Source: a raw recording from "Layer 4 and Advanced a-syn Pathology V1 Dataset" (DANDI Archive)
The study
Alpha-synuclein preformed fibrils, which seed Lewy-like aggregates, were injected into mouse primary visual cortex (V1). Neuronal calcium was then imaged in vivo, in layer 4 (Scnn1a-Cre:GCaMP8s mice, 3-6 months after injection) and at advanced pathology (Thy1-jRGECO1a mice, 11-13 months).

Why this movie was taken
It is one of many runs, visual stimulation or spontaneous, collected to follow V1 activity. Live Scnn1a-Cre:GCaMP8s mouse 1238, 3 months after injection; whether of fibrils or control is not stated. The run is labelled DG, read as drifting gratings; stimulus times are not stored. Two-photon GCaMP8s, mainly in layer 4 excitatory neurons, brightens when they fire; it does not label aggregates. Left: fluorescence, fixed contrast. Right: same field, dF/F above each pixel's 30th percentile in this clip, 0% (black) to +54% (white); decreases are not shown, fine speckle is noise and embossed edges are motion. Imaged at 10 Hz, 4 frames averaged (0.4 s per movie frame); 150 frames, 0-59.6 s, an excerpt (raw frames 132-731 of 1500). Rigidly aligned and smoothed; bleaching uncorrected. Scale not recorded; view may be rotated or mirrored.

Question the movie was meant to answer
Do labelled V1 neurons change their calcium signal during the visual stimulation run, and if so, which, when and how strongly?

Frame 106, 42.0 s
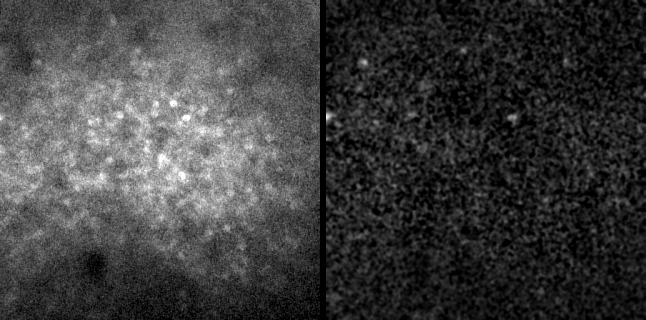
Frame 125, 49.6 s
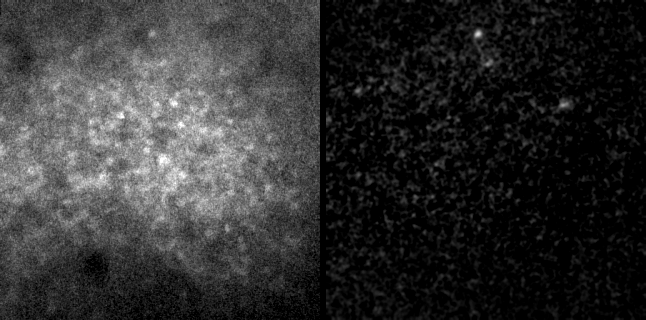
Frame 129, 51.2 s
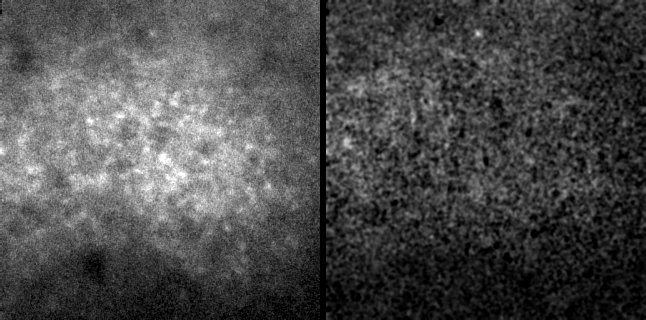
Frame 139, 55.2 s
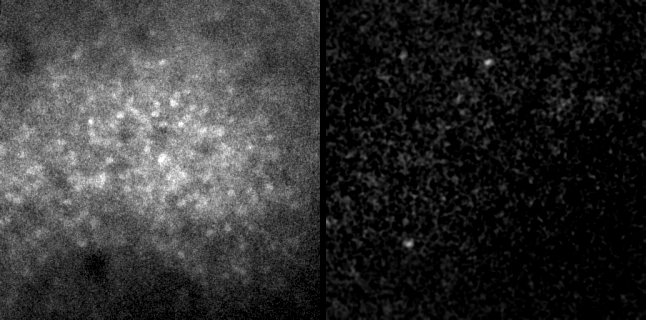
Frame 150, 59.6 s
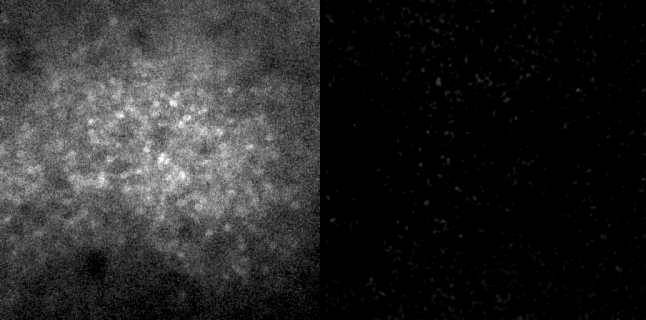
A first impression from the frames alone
Cells from separate earlier episodes fire together right after a tissue movement. Seen: the tissue softens from 49.6 to 51.2 s and shifts at 51.6 s. At 52.4 s at least eight somata stand out over a quiet background. They include the long-active central neuron and its neighbour from 9-11 s, the sparse-tissue pair from 44 s, the cell bright at 49.6 s, and a previously silent cell with the largest rise of the clip (about 85%). The shared diffuse signal does not follow them. Inference: groups that were active apart are briefly joined, either as a recurring ensemble or through a movement- or arousal-linked input. The order (diffuse rise, movement, then sparse strong firing) is not explained by the background. Refocusing alone is unlikely, because by 54.4 s the tissue looks as it did earlier while two cells stay strong.

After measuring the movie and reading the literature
Scattered cells fire together during a tissue jolt
When the imaged brain tissue jolted once, about ten scattered nerve cells lit up together for a few seconds, including 7 of 21 cells that had been active at other times in the preceding 50 seconds, but the recording cannot show whether movement, a visual stimulus or chance timing brought them together.

What cannot be tested comes first. There is no record of running, whisking, pupil, stimulus times or focal depth, and only one large event, so its cause is open.

What is seen is solid. At about 51-52 s the tissue was displaced or defocused more than at any other time in the minute, and about ten scattered somata brightened together. Among 306 sites picked from the mean image of frames 1-125, up to 10 were active at once, against at most 6 earlier and 9 in the highest of 2000 shuffles; almost none dimmed. The strongest cell had been silent within the excerpt and rose 65% after local background subtraction.

The membership claim holds in a weaker form. With sites chosen blind to the event, 7 of 21 earlier-active cells joined, where time-shifting predicts 2.2 (p=0.003). Fourteen did not, and an earlier window already held 6 of the 21 together. So cells from separate episodes did overlap, but a large joining of groups is not shown. Two cells (C, D) were already active before the movement and were boosted, not ignited. The diffuse rise is ordinary: earlier peaks recruited at most one cell. The proposed three-step order therefore reduces to movement with firing.

Refocusing is unlikely: the tissue image returned by 53.2 s while cells decayed over 2-5 s, and their traces are weakly related to the event tissue state. Processing could not create the rises, but averaging, alignment and the short excerpt limit claims about order and silence.

Movement or arousal is favoured because all 7 onsets in the window follow the start of the displacement and outlast it, and some minor displacements are followed by onsets. The evidence is modest. Two of three other grating runs show onsets clustering at movement, but onsets also precede those bouts, none of three outlast one of them, and larger synchronous episodes occur without marked displacement. A grating response or ordinary synchrony that happened to coincide is not excluded.

Whether the set recurs cannot be told. In another run of the same field, none of 11 event cells responded at exact mapped positions at movement bouts; with 4-pixel tolerance 4 of 11 did, no more than other somata (46 of 232, p=0.17). Recent activity as the rule for joining has p=0.018, but three of seven joiners were simply still active at frame 125.

The nearest opened paper, PMC8643497, already reports that spontaneously active cells are the more active ones during whisking, in both control and fibril-seeded mice; layer 4 locomotion responses in V1 are also known (PMC5030095). This is one more example of a known kind. The injection group is not stated, so nothing follows about synuclein pathology.

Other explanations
1. Grating response, or spontaneous synchrony, coinciding with movement (about 33%). For: the run is labelled DG; synchronous episodes without movement are common; a neuropil bump near 16.4 s appears in all four DG runs and not in the two spontaneous clips. Against: runs aligned by raw time correlate weakly (-0.17 to 0.30); the clip's earlier diffuse peaks recruited at most one cell. Not excluded.
2. Focus change bringing somata into plane (about 7%). Against: cells outlast the tissue change by 2-3 s; no dimming counterparts; event-cell traces elsewhere correlate weakly with the event tissue state (r 0.29 or less). For: frames 131-132 are optically distinct; axial position was not measured.
3. A recurring fixed ensemble (about 5%). No recurrence in this clip. The same field in rec_16239045 gives no support: 0 of 11 at exact positions (cell M, mapped the same way, rises 0.51). But exact mapping may miss cells: with 4-pixel tolerance A, B, F, K (4 of 11) exceed threshold, no more than other somata (46 of 232, p=0.17), and B and F also do so in a quiet window. Neither shown nor excluded.
4. Display projection, averaging or excerpting: could not create soma-sized rises seen in the left panel, but 4-frame averaging blurs order below 0.4 s, rigid alignment hides lateral shifts, the 30th-percentile baseline favours sparse events, and the 60 s excerpt makes 'previously silent' hold only within it.

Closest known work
Nearest: PMC8643497 (passages opened). Same: awake two-photon imaging in a fibril study; spontaneous activity level strongly correlates with whisking-associated activity in control and seeded mice; whisking-associated correlations rise in seeded mice. Differs: S1 layer 2/3, 9 months after striatal injection, whisking filmed, 7 mice per group. Left as new here: only the single example in V1 of a layer 4-targeted mouse, treatment unknown.
PMC5030095 (passages opened): layer 4 excitatory V1 neurons respond to locomotion much as layer 2/3 do, depending on context.
PMC8376248 (passages opened): stable and transient visual cortex ensembles, some neurons correlated with locomotion; layer 2/3.
PMC5289925 (passages opened): mostly stable locomotion modulation of V1 neurons over 14 days.
PMC7318612 (passages opened): axial motion during running distorts bouton signals in V1, somata less so.

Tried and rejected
Phase-correlation registration locked onto pixel noise; template correlation used instead. No repeated frames. Right panel saturates at 54%, so left-panel traces were used. My earlier 6 of 8 membership count was selection-biased and replaced by 7 of 21. My earlier statement that event cells were not recruited in the other run was too strong and is narrowed. Overlap of active sites between the two runs: 4 of 18, null 1.6, p=0.07. Raw-time alignment gave no usable stimulus clock. The diffuse rise as trigger was rejected as ordinary.

